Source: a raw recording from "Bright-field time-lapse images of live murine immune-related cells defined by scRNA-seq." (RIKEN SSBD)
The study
Single live mouse cells were filmed without labels, then isolated by an automated cell picker and profiled by single-cell RNA sequencing, which gave each cell its type. One set covers three cell lines (T cell, leukemia, hematopoietic progenitor), imaged as a mixture (inferred from the file name); another covers primary CD4+ T, CD8+ T and B cells from blood.

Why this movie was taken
It is one of many single-cell recordings in a collection pairing live images with sequencing-defined cell type; it was not chosen for any event. This cell was assigned to the hematopoietic progenitor line. Greyscale bright field, Nikon Ti2-E inverted microscope, 20x objective, one focal plane; brightness is optical contrast and depends on focus, not a reporter. 30 frames, 1 min apart, 0 to 29 min. The field is a 32 x 32 µm crop, enlarged 4x to 0.08 µm per pixel with fixed contrast; no frames dropped or averaged. The crop appears re-centred on the cell in each frame (inferred), so travel across the dish cannot be read. No treatment is recorded; medium, temperature and substrate are unknown.

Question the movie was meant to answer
What do the outline, size and internal texture of this cell look like over 29 min, and do they change?

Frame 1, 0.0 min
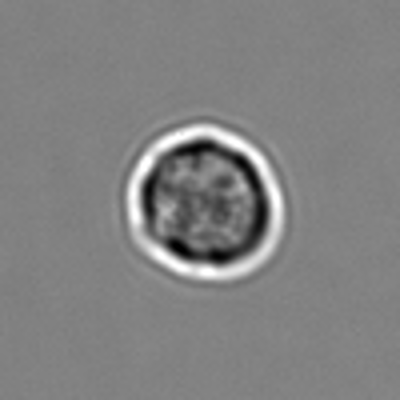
This is a single mouse hematopoietic progenitor-line cell, a type that normally grows in suspension. Such cells usually have a large nucleus, often with prominent nucleoli, inside a thin shell of cytoplasm carrying mitochondria and vesicles. Beneath the membrane, an actin-myosin cortex pulls the surface inward against internal pressure and so rounds the cell; local changes in cortical tension or in membrane-cortex attachment let it bulge, ruffle or polarise. The recording asks how much the outline, size and interior of this untreated cell vary over half an hour, so that appearance can be paired with its transcriptome.

At the start the cell is rounded and compact, about 10–12 µm across, with a continuous border that suggests an intact membrane. It is not perfectly spherical: one blunt corner and a flattened stretch on the opposite flank suggest that cortical tension is uneven, or that the cell touches the dish weakly. It extends no lamellipodium, uropod or blebs, and shows no cleavage furrow. The mottled interior probably combines nuclear texture with organelles, since refractive differences make the contrast; without a label, no patch can be assigned to nucleolus, chromatin or mitochondria. The cell looks like a viable, unspread interphase cell, though one frame cannot establish that.

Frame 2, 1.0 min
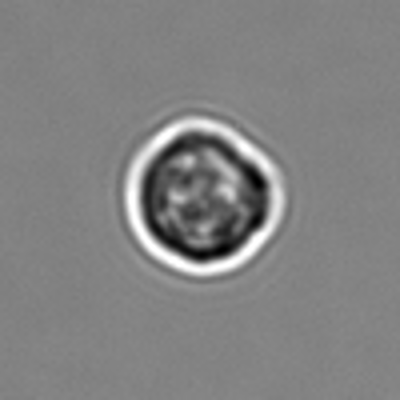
The cell's surface is remodelling within a minute: one flank now stands out as a broad, low bulge, roughly 5 µm wide and somewhat under 1 µm high, with a shallow dent on each side. The relief comes about equally from two movements: the flank itself shifts outward by a few tenths of a micrometre, and the cortex beside it draws in by about half a micrometre. The flattened stretch on the opposite flank has meanwhile rounded out, and overall size is about the same, so the cell has redistributed its contents rather than swollen.

The granular interior stops short of the bulge, which looks more uniform. That would fit cytoplasm flowing into a locally weakened or detached cortex, as in a bleb, or a blunt actin-driven protrusion that excludes organelles; stronger contraction of the neighbouring cortex could squeeze it out equally well. One frame cannot separate these, and a suspended cell rolling to present a different profile could also contribute.

The internal patches have changed arrangement and become more contrasted. Organelle movement or rotation could do this, but so could a small focus shift, so it is not evidence of nuclear change. The border remains continuous, consistent with an intact cell.

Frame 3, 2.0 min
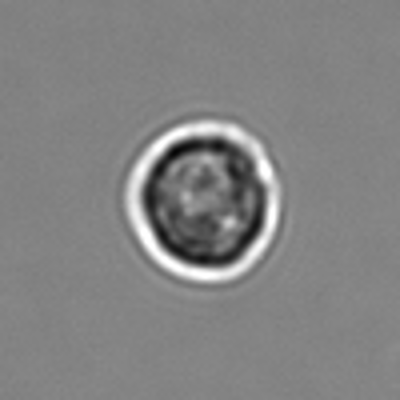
The cell has largely taken back its broad bulge within a minute and is rounder, while a lower swelling, about 4–5 µm wide and well under 1 µm high, now sits roughly an eighth of a turn around the same side, ending in a small notch. Overall size is about the same, so this is still local reshaping without obvious swelling.

Reversal this fast fits a bleb-like cycle: in other cells, actin and myosin reassemble under a detached membrane and pull it back in about a minute or two, while pressure can open a neighbouring weak spot. A shallow protrusion travelling along the cortex would look similar, and rolling of the whole cell remains possible, since the internal patches have rearranged too.

Mottled texture now reaches close to the border where the bulge had been, as expected if organelles refilled that cytoplasm, though rotation or focus could also explain it. The cell shows no lasting front or rear.

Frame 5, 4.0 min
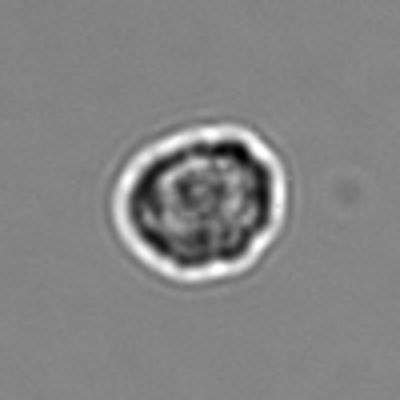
The cell keeps remodelling its surface, and now does so at several sites at once. By 3 min it has lost the low swelling and notch, and instead shows a blunt corner, a shallow dent beside it and a tapered opposite end. A minute later it is clearly elongated, about 12 by 14 µm, with several shallow lobes separated by small dents along roughly half its border, while the other half stays smoother. No lobe rises more than about 1 µm.

The cell's projected area grows by nearly a tenth between 2 and 4 min. It may have become longer and flatter at constant volume, or turned to show a broader profile; one plane cannot exclude a small volume gain.

Changing lobes and dents suggest a cortex whose tension or membrane attachment varies from place to place, perhaps with small blebs or ruffles forming and being pulled back. The multiple sites make simple rolling of one fixed bulge less likely, though rolling may contribute. The interior has sharper patches, which organelle movement or focus could explain. The dents do not form a paired furrow, so nothing here indicates division.

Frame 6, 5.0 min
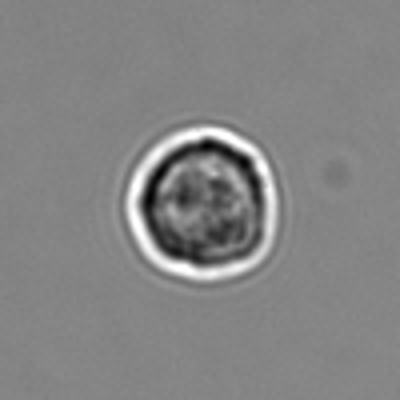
The cell has pulled itself back toward a round shape, losing within a minute both its elongation and most of its lobes. Its long axis shortens by about 1.6 µm while the short axis hardly changes, leaving it about 12 µm across including the bright rim. Probably the actin-myosin cortex has regained more even tension and drawn the small protrusions in. The rounding is incomplete: a shallow dent with a blunt corner persists on one flank, and a slight notch remains on the opposite side.

The cell's projected area falls by roughly a tenth, but this need not mean lost volume, because a cell that rounds up can become taller.

Several internal patches keep nearly the same places, including two dark patches beside the centre with a pale band beyond them, turned by only a few degrees. An elongated cell tipping end-on would scramble that layout, so real contraction of the outline is the likelier cause. A thin arc now parallels the border on one side; it could mark a cytoplasmic margin or a retracting bleb, but nothing here identifies it.

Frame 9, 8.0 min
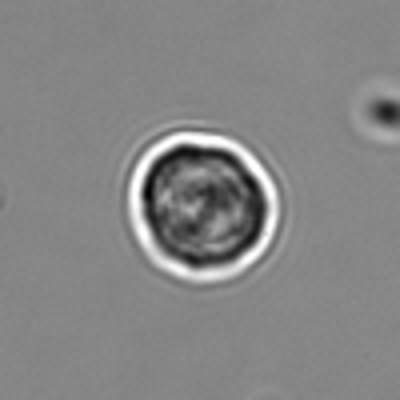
The cell goes through another cycle of deforming and rounding up. At 6 min it lengthens to about 13 µm and carries a dent on one flank. By 7 min its longer axis lies almost at right angles to the earlier one, and a broad lobe, roughly 7–8 µm across, sits between two notches. By 8 min it has taken the lobe back and is about 12 µm wide, with only blunt corners left.

A curved line runs about 2 µm beneath the lobe's border at 7 min. It could be the edge of the nucleus or the old cortex left beneath a bleb, and the paler, patchy zone outside it would then be cytoplasm that flowed in. Retraction within a minute fits cortical actin and myosin regaining tension, though the turned long axis could partly be rolling.

The cell's projected area rises by about 6% up to 7 min, then falls by a tenth in the last minute, ending slightly below its 5 min value. Swings that fast in both directions suggest reversible flattening, rounding or tilt rather than gain and loss of volume. No stable front has formed.

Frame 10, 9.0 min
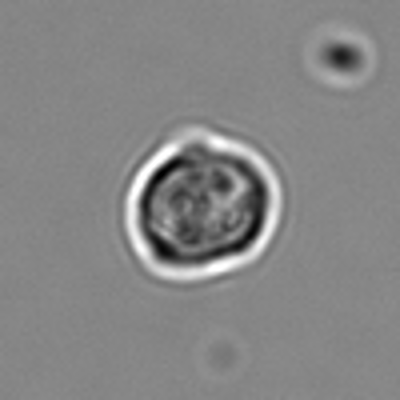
The cell now pushes out a much narrower protrusion than its earlier lobes: a blunt knob about 2.5–3 µm wide and 1 µm high, near where a blunt corner sat at 8 min. Its faint edge and pale content suggest a thin pocket holding little dense material, as expected if fluid cytoplasm enters a small bleb before organelles do. A small actin-driven ruffle, or a protrusion tilted out of the focal plane, could look similar.

The opposite flank has flattened into a shallow dent, while overall width stays near 12 µm, so the cell is again reshaping locally without obvious swelling.

The granular interior is bounded along much of its edge by a pale line, which separates from the border at one corner. This could be the nuclear edge, with cytoplasm filling the corner, but a diffraction fringe is also possible. The interior patches are sharper and rearranged, through organelle movement, rotation or focus.

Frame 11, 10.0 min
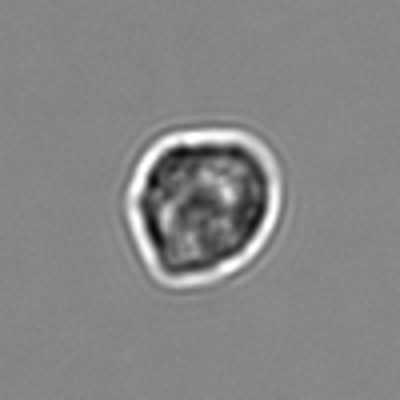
The cell has lost its narrow knob within a minute, and that stretch of surface is now nearly flat. The short lifetime fits a small bleb pulled back by a reassembling actin-myosin cortex, though a small ruffle folding back would look much the same.

Roughly opposite, the cell now tapers to a blunt corner between two straightened flanks, with a small notch along one of them. The taper draws its length out to nearly 14 µm while its width stays near 12 µm, and its projected area rises by about 6–9%. A longer, flatter or tilted cell would give that without real swelling. Unlike the pale knob, this corner has granular texture reaching almost to its tip, so organelles or the nucleus probably extend into it; that suits a cell body drawn out by uneven cortical tension better than a fresh, organelle-free bleb.

The pale line around the interior is no longer continuous, so it cannot be taken as a stable nuclear edge. Two out-of-focus particles have left the cell's surroundings, so the cell or the particles moved; rolling could therefore contribute to both the new outline and the rearranged interior.

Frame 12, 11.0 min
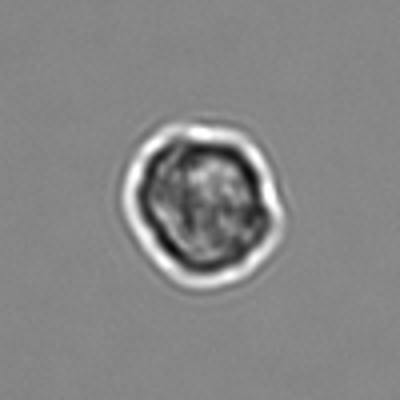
The cell has drawn in its tapered corner within a minute and now bulges elsewhere, so that taper was another brief deformation and not the start of a stable rear. A small swelling, about 4 µm wide and under 1 µm high, stands out on a flank that was smoothly curved, with a shallow dent beside it. The cell measures about 12 by 13.5 µm and its projected area rises a further 4–5%, making roughly a tenth or slightly more since 9 min. Spreading into a flatter shape is a likely cause, but volume cannot be read.

Dark, patchy texture extends into the new swelling, unlike the pale knob at 9 min. Organelles may already have entered it, or the cortex beside it may have contracted and pushed cell body outward; an actin-driven ruffle is also possible.

Roughly across the cell, a low shoulder has a thin oblique line beneath its border, recalling the line under the 7 min lobe. It could be a membrane fold, old cortex or nuclear edge. The main pale and dark zones of the interior have likely counterparts a minute earlier, turned by only about 10°. Large rolling is therefore unlikely, and the lost taper and new dent probably reflect real reshaping of the surface.

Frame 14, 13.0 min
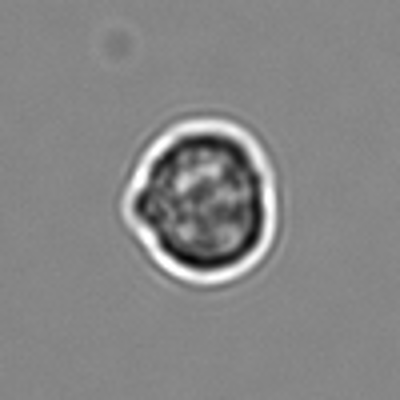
The cell again rounds up and then pushes out at a new site. By 12 min it has taken back the swelling and dent, leaving a nearly round outline with only blunt corners. A minute later it extends a blunt, pointed bump, about 4 µm wide and 1 µm high, on the opposite flank, while most of its remaining border is smooth.

That smoothness suggests the cortex is holding fairly even tension except at one weak or actively protruding spot, fitting either a small bleb or an actin-driven ruffle. Unlike the pale knob at 9 min, this bump looks dark almost to its tip; organelles may have entered, though the dark fringe inside the rim could fill so small a space.

The cell probably made this bump afresh rather than carrying the 11 min swelling round by rolling. Its internal patches keep much of their layout, turning by about 30° up to 12 min and only about 10° in the next minute, far less than the half turn such rolling would need. Overall width stays near 12–13 µm, so there is still no obvious swelling and no lasting front.

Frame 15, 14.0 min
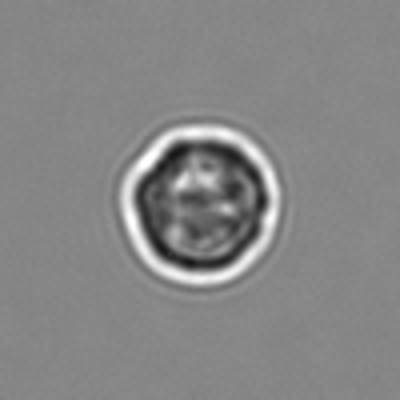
The cell has replaced its pointed bump with a broad, blunt shoulder within a minute. The concave flank on one side of the bump has filled out into a smooth curve, while a shallow dent remains on the other side. Cytoplasm has probably spread the narrow protrusion sideways as the cortex around it relaxed, though the bump could also have been pulled in while the neighbouring flank bulged. Across the cell, a small notch and a flattened stretch now interrupt a border that was smooth, so uneven tension or attachment has reappeared there.

The interior again keeps its layout, more clearly than in the preceding minutes: a pale region above a dark central patch, a dark patch to one side and a pale spot near the opposite flank all have likely counterparts, turned by only about 10° and in the opposite direction to the previous turn. Large rolling is therefore unlikely, which favours real surface remodelling. A thin pale arc beneath part of the border could be nuclear edge or a diffraction fringe. Width stays near 13 µm, without obvious swelling.

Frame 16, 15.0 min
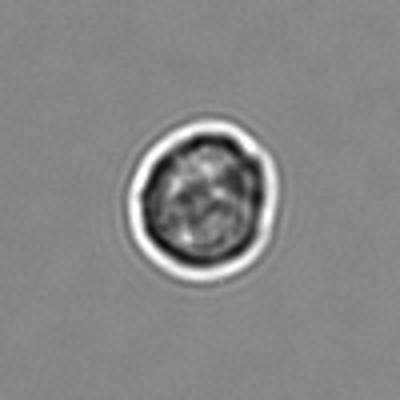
The cell has smoothed one flank and indented another within a minute. The dent and blunt shoulder left from the pointed bump are now a nearly even curve, so that cycle of protrusion and recovery took about two minutes. Across the cell, a sharper notch borders a low swelling about 5–6 µm long and well under 1 µm high, which ends in a flattened stretch. Cortical tension has probably evened out on one side while becoming uneven on the other; a shallow bleb or small ruffle beside the notch would both fit.

The central dark patch, the dark patch toward the swelling and several pale spots again have likely counterparts, turned together by about 15°. This reverses the turn of the minute before, so the cell or its contents are rocking rather than rolling steadily. A turn that small could carry the earlier notch only part of the way, and it would not erase the dent, so local remodelling is still needed. The cell is slightly narrower, about 12 by 13 µm, which shape or tilt could explain without lost volume.

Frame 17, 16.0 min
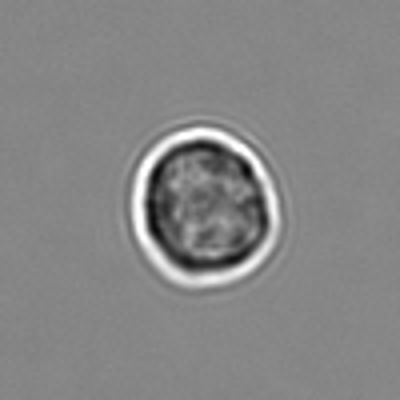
The cell has taken back the sharp notch and the low swelling beside it within a minute, leaving only a faint inflection where the notch was. That stretch now runs almost straight into a blunt corner, and the flattened stretch beyond the swelling has filled out. The cortex has probably evened its tension there, drawing in a shallow bleb or ruffle while cytoplasm shifted into the neighbouring flank. Across the cell, a smooth curve has straightened between blunt corners, so tension is still not uniform.

The cell stays about 12 by 13 µm, so it has redistributed its contents without obvious swelling or shrinkage.

The internal patches are fainter, and the brightest spots seen a minute ago are gone or dimmed. Few patches can be matched with confidence, so the modest turn seen earlier cannot be followed further. Organelle movement, tilting of the cell or a small focus shift could each explain this, and it is not evidence of nuclear change.

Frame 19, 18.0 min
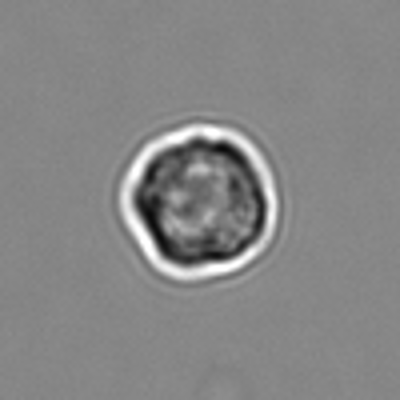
The cell goes through another fast cycle of bulging and retraction, then becomes uneven at several sites at once. By 17 min it has pushed out a broad, blunt lobe, about 5–6 µm wide, lengthening to roughly 13 µm while a dent forms on one side of the lobe and the flank across the cell flattens and dents. The granular interior stops short of the lobe's tip, leaving a smoother zone, as expected if cytoplasm enters a bleb ahead of organelles; a blunt actin-driven protrusion could look similar.

By 18 min the cell has drawn the lobe in and is about 12.5 µm across in both directions. Its border is now angular, with a small peak near the former lobe, a blunt corner, a straight flank and a shallow dent. Probably the cortex recovered tension unevenly, or several small ruffles or blebs are active.

The internal patches have rearranged at each step, so rolling may contribute. The cell shows no obvious swelling, paired furrow or lasting front.

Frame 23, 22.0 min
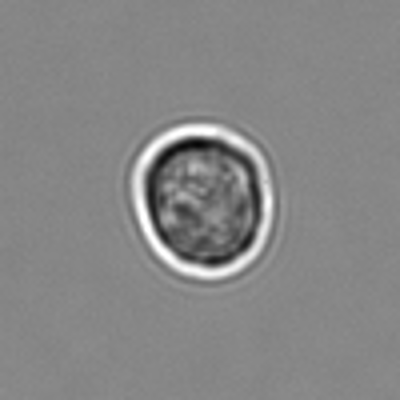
The cell passes from its most uneven surface in this interval to one of the smoothest outlines of the movie. At 19 min it lengthens to about 13 µm: a sharp notch separates a broad lobe from a finely scalloped flank, and a blunt taper forms nearby. By 20 min it has lost the notch and scallops, leaving a faint-edged corner where the lobe was. It is nearly round by 21 min, then a smooth oval, roughly 11 by 12.5 µm, at 22 min.

Actin and myosin have probably drawn in several blebs or ruffles and evened cortical tension. From 21 to 22 min, a dark patch beside the centre and parts of the surrounding texture keep their places to within a few degrees, so large rolling is less likely during that last smoothing. The match from 20 to 21 min is only tentative, so a turn may have helped hide the notch and scallops.

The cell's projected area falls by about 7% in the last minute and by about a tenth over the three minutes of smoothing, but tilt or added height could explain this without lost volume. The smooth oval shows no furrow, and one frame cannot tell whether the surface has quietened for long.

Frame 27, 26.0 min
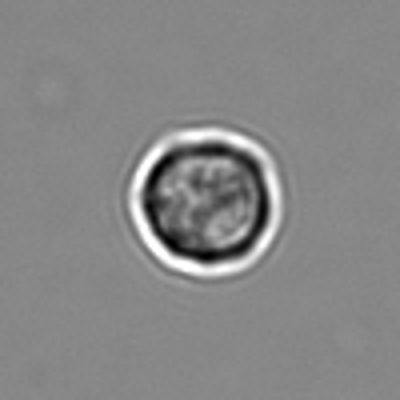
The cell's smooth oval was only a brief pause: its surface quickly becomes uneven again, then rounds up. By 23 min it has a blunt corner beside a flattened flank, and by 24 min a more angular outline. At 25 min it lengthens to about 13 µm and carries several shallow lobes; the broadest, about 7–8 µm across, sits between two dents. Its projected area rises by about 8% in that minute, which flattening or tilt could explain without swelling. By 26 min it has lost the dents and is nearly round, about 12 µm across, with blunt corners.

Actin and myosin probably contracted unevenly around the cortex, squeezing cytoplasm into the lobe, then evened out; blebs or ruffles could also contribute. The paired dents resemble a furrow, but they lie off-centre and vanish within a minute, which argues against division.

A dark patch beside the centre has a possible counterpart from 24 to 25 min, but the internal pattern as a whole cannot be matched with confidence in any of these minutes. Rolling, organelle movement or focus may therefore contribute throughout, including while the dents formed.

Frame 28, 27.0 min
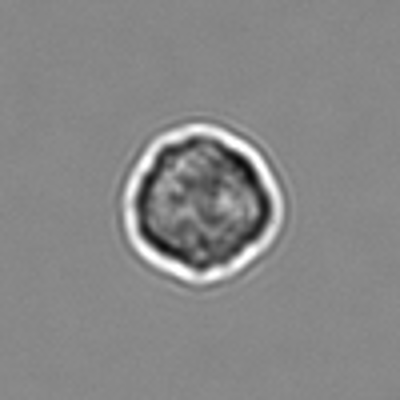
The cell ends its near-round phase within a minute and deforms at several sites together, becoming roughly polygonal. Blunt peaks, each under about 1 µm high, now stand at opposite ends, with straightened or slightly dented flanks between them and a small shoulder beside one peak. Cortical tension or membrane attachment has probably become uneven again, so that some stretches pull in while cytoplasm fills the corners; several small ruffles or blebs would look similar. Patchy texture, including a small pale spot, reaches almost to the tip of one peak, which suits cell body drawn into a corner better than a fresh, organelle-free bleb.

The cell's projected area rises by about 6–8%, to about 12.4 µm across, within its earlier range. Flattening, tilt or focus could explain this without swelling. The interior is finer-textured, and the pale, arc-edged region from 26 min has no clear counterpart, so rolling may contribute. The shallow dents form no paired furrow.

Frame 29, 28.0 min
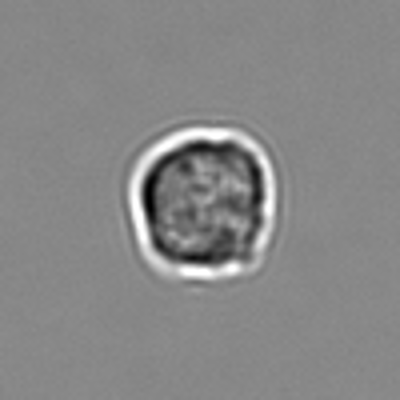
The cell has drawn in its blunt peaks within a minute, pulling one whole flank inward by about 1 µm, and one small corner now pushes out between two straightened flanks. The corner is about 2 µm wide and stands roughly 0.7 µm proud of the general outline. Its faint edge and the pale strip leading into it recall the 9 min knob, so it is probably a thin pocket of cytoplasm in a small bleb or ruffle, though a fold tilted out of focus would look similar. Strong contraction of the flank beside it could have helped squeeze cytoplasm into this corner. That flank is slightly scalloped, and a shallow notch interrupts the border at the opposite end, so cortical tension or attachment is still uneven, while the remaining border is smooth.

The cell's projected area falls by only about 2–5%, to about 12.2 µm across, so it undoes only part of the rise at 27 min. This is within the usual minute-to-minute variation and gives no sign of swelling or shrinkage. The internal patches cannot be matched with confidence, so rolling may have moved the peaks out of profile. The cell shows no paired furrow.

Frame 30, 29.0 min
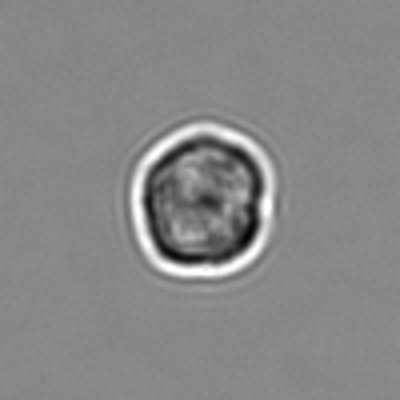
The cell ends the recording still remodelling: within a minute it has drawn in the small faint-edged corner, leaving a smooth curve there. That short lifetime fits a small bleb or ruffle pulled back by cortical actin and myosin. At the opposite end, the shallow notch has given way to a blunt peak between two straightened flanks, and the scalloped flank is smoother except for one small dent. Cortical tension has probably evened out around the old corner while staying uneven elsewhere.

The cell stays about 11.5 by 12.5 µm, so contents have shifted without obvious swelling. A pale patch near the margin has a possible counterpart, but the dark central patch cannot be matched confidently, so rolling or focus may contribute.

Over 29 min, the cell's outline changes nearly every minute while its size stays within a narrow range. It forms no lasting front, division furrow or sign of rupture, which suits a viable, unspread cell with an active cortex, though the molecules driving it remain inferred.

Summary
This hematopoietic progenitor-line cell stays unspread while continually remodelling its surface. In such cells, an actin-myosin cortex pulls inward against internal pressure; where tension or membrane attachment is uneven, the surface bulges or dents. That mechanism is inferred here, since nothing is labelled.

The cell starts compact, forms a broad low bulge at 1 min and largely withdraws it by 2 min. It is elongated and lobed at 4 min, has a two-notched lobe at 7 min, and is rounder by 8 min. A narrow pale knob lasts only around 9 min, a taper lengthens the cell at 10 min, and a blunt, pointed bump appears at 13 min and is smoothed away by 15 min. After a broad lobe at 17 min and a notched, scalloped border at 19 min, the cell becomes a smooth oval at 22 min. It turns lobed again at 25 min, rounds up at 26 min, and ends roughly polygonal at 29 min. It shows no lasting front, division furrow or rupture.

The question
The movie answers partly. Outline is answered clearly: the cell is rounded but irregular, and outlines one minute apart are almost unrelated, as the bump at 13 min, smooth oval at 22 min and peak with a side dent at 29 min show. Size stays near 11–14 µm across, rim included. Projected area swings by up to about a tenth within one to three minutes (up at 4, falling at 5 and 8, up from 9 to 11, falling from 19 to 22, up at 25 min). The outer edge encloses about 5% less in the second half, but the inner edge barely changes and the rim narrows slightly, so focus or height is as likely as shrinkage; volume cannot be read from one plane. The interior stays mottled. Its layout persists convincingly from 10 to 15 min and from 4 to 5 min, and more weakly from 21 to 22 min; elsewhere matches are little or no better than chance. Organelle movement, rolling and focus cannot be separated there, so lasting internal change remains unresolved.

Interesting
1. The cell repeatedly protrudes and retracts within one to two minutes at changing sites. This could mean a weakly attached or fluctuating cortex, without stable polarity. Blebs in other cells expand in about 10–30 s and retract over 1–2 min [PMC4632591], so one-minute frames would miss their growth. Other progenitor-line cells in the collection also reshape without a lasting front, whereas one leukemia cell keeps a front and tail. I am confident of the reshaping, less so of blebbing. Filming membrane and F-actin markers every few seconds, with and without a myosin II inhibitor, would separate blebs from ruffles.

2. Some protrusions look pale or smooth (1, 9 and 17 min), while others are textured almost to their tips (10, 11 and 27 min). Fluid-filled blebs and drawn-out cell body may coexist; confidence is low to moderate because focus matters. Three-dimensional imaging of membrane, nucleus and mitochondria would test it.

3. From 10 to 15 min the internal layout turns by about 40° up to 12 min, then rocks back and forth by about 10–15°, while the surface forms and loses a swelling and a bump. Large rolling therefore does not explain those protrusions; confidence is moderate. The layout is lost in most other intervals, where intermittent rolling, organelle mixing or focus could explain it. A nuclear label with surface beads, tracked in three dimensions, would show whether the whole cell or only its contents move.

